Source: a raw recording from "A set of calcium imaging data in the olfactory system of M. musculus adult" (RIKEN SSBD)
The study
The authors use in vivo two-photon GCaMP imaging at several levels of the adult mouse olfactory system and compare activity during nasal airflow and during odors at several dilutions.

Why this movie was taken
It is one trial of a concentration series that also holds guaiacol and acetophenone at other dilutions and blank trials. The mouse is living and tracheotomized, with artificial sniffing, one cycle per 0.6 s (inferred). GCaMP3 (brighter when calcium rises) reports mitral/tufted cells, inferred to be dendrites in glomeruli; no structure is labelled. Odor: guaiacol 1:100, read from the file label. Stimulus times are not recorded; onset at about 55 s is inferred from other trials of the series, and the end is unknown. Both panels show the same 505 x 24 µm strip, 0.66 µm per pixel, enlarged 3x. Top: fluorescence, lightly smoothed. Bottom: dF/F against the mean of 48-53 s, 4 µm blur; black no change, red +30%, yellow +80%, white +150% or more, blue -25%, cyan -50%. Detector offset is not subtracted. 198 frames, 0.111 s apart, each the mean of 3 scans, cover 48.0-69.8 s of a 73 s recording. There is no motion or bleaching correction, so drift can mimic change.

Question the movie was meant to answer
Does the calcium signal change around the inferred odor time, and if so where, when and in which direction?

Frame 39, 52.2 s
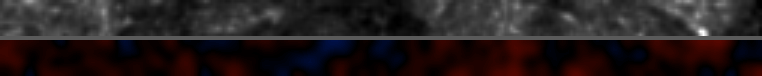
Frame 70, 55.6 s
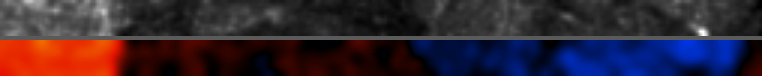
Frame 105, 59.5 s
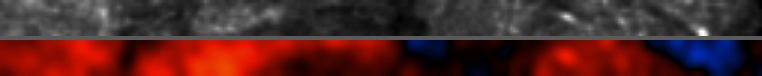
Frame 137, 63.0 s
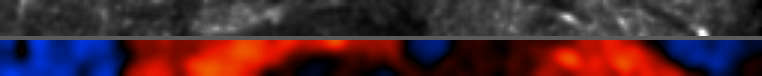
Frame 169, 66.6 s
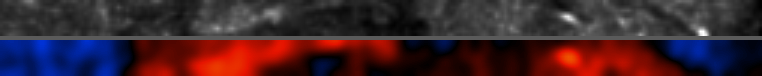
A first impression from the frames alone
Odor splits a shared sniff rhythm into nearly opposed phases in neighbouring glomeruli. Measured in the notes: both peaked together before odor. During odor the first leads by about 0.2 s of a 0.6 s cycle, and afterwards the lead shrinks to about 0.1 s. The sheets agree: at 59.5 s the first is bright, and at 59.7 s it has faded while the neighbour stays bright. Established: mitral/tufted cells can carry odor information in sniff phase. Inference: strong input crosses threshold earlier in each airflow pulse, while a weakly driven or inhibited neighbour is delayed. A single shared movement cannot create opposite phases in adjacent regions.

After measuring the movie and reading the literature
Guaiacol shifts neighbouring glomeruli's sniff rhythms in opposite directions
In one trial in one mouse, olfactory bulb patches that had brightened together with every artificial sniff became almost opposed during guaiacol, one moving about 0.14 s earlier and its neighbour about 0.08 s later.

What cannot be tested comes first: the 28 Hz scans, the sniff trace and repeat trials are missing, and the source paper could not be opened. Everything below is one mouse, one trial per condition.

In the olfactory bulb, each artificial sniff brightens mitral/tufted dendrites even without odor. Before guaiacol the leftmost region (G1) and the next large region (G2) do so together, correlation 0.96; in 10 of 10 cycles they peak within 0.045 s.

During guaiacol 1:100, G2 lags G1 by 0.215-0.262 s in 9 of 9 cycles of 0.6 s, and correlation becomes -0.72 and -0.83. G1 moves 0.14 s earlier; G2, the strip between and G5 move 0.07-0.09 s later. The phase changes over about 6 um at G1's border. Trend removal, waveform, drift and clipping do not produce this; simulated three-scan averaging of in-phase rhythms gave at most 0.015 s.

At guaiacol 1:2700 the lag is half as large (0.093-0.139 s, 9 of 9 cycles). In the blank no cycle of 31 exceeds 0.032 s, although its unexplained G2 rise means it may not be wholly odor-free. Acetophenone nearly silences G1's rhythm, so it cannot test this pair well; its strongly driven regions advance by 0.04-0.14 s depending on region, dilution and method.

The observation is confirmed. The explanation is only partly supported. Strong input crossing threshold earlier fits G1, but the "neighbouring neuropil" is excited 55-71%, not weak, and the suppressed G6 is not delayed. G1's advance grows while its level falls. Addition of an odor component with region-specific timing fits the shifts of G1, G2 and G5 at both dilutions, but has nearly as many parameters as data, misfits amplitude, and gets the gap's dose order wrong. Cause therefore remains open: receptor input, inhibition, cell type and arrival of odor were not separated.

The nearest opened paper, PMC7378796, reports graded phase advance in putative mitral cells. The likely source, whose title is "Mechanosensory-based phase coding of odor identity in the olfactory bulb", probably covers the general effect. What remains is a clear example of an excited neighbour delayed while G1 advances. A dose dependence in 2 of 5 regions seems at odds with the concentration invariance I recall from that paper's abstract, but with one trial per dilution, and a simple additive account, it is a weak lead.

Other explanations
1. Movement, focus (<0.02): steady registration, including acetophenone (0 px in 198 of 198 frames); opposite shifts.
2. Detrending or waveform (<0.03); both peak and trough move. 
3. Averaging, excerpting, display (<0.02): simulated at most 0.015 s; the blank has the same processing. Display smoothing limits only border sharpness. Original scans untested.
4. Calcium elevation or GCaMP3 kinetics alone (0.05): blank G2 rises +44% with +0.005 s shift; after guaiacol 1:100 G2 stays +69% while delay falls to +0.035 s. May add to size.
5. Threshold crossing by strong input: 0.4 for G1's advance, 0.1 for the opposite pair. Needs spikes or input imaging.
6. Inhibition or mitral/tufted mixture: 0.3 as contributor; needs cell labels.
7. Odor sorption and arrival in the nose: 0.2 as contributor; needs receptor-cell imaging.
8. Out-of-focus mixing: may blur the border and the gap, but cannot by itself make a new phase in both G1 and G2 (<0.05).

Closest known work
Nearest opened: PMC7378796. Putative mitral cells advance from 268.6 to 206.7 ms during excitatory odor responses, graded with rate; tufted cells barely shift. Same: odor-evoked, graded advance. Left as new: simultaneous delay of an excited neighbour, giving near-opposition at a border.
Iwata 2017 (no PMC id found, not opened): probably this dataset and this general finding.
PMC8059884 (opened, passages): input latency is glomerulus- and odorant-specific; glutamate imaging, no opposed pair in passages read.
PMC12236928 (opened, passages): glomerular latency ranks swap between odors; late M/T responses vary with concentration; onset latency rather than steady phase.
PMC6597857 (opened, passages): artificial inhalation imaging; no phase-concentration series in passages read.
PMC10957668, PMC8369031 (opened, passages): reviews, background.

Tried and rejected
Drift, repeats, clipping, trend, waveform and averaging as causes. Fixed 1.6635 Hz let phase creep in the blank; 1/0.6 s removed it. First registration of acetophenone jumped 67 px when the pattern changed; a bounded rerun gave no shift. G3-G1 lags are scattered and wrap; G4 is weak and shifts +0.04 s even in the blank. The acetophenone 1:8100 advances shrink under the derivative (G3 -0.070 to -0.039, G5 -0.109 to -0.083 s), so their size depends on the method. G5-G1 lag at 1:2700 stays 0.04-0.05 s after odor. The blank's G2 rise (+44%) is unexplained, so the blank may not be fully odor-free.

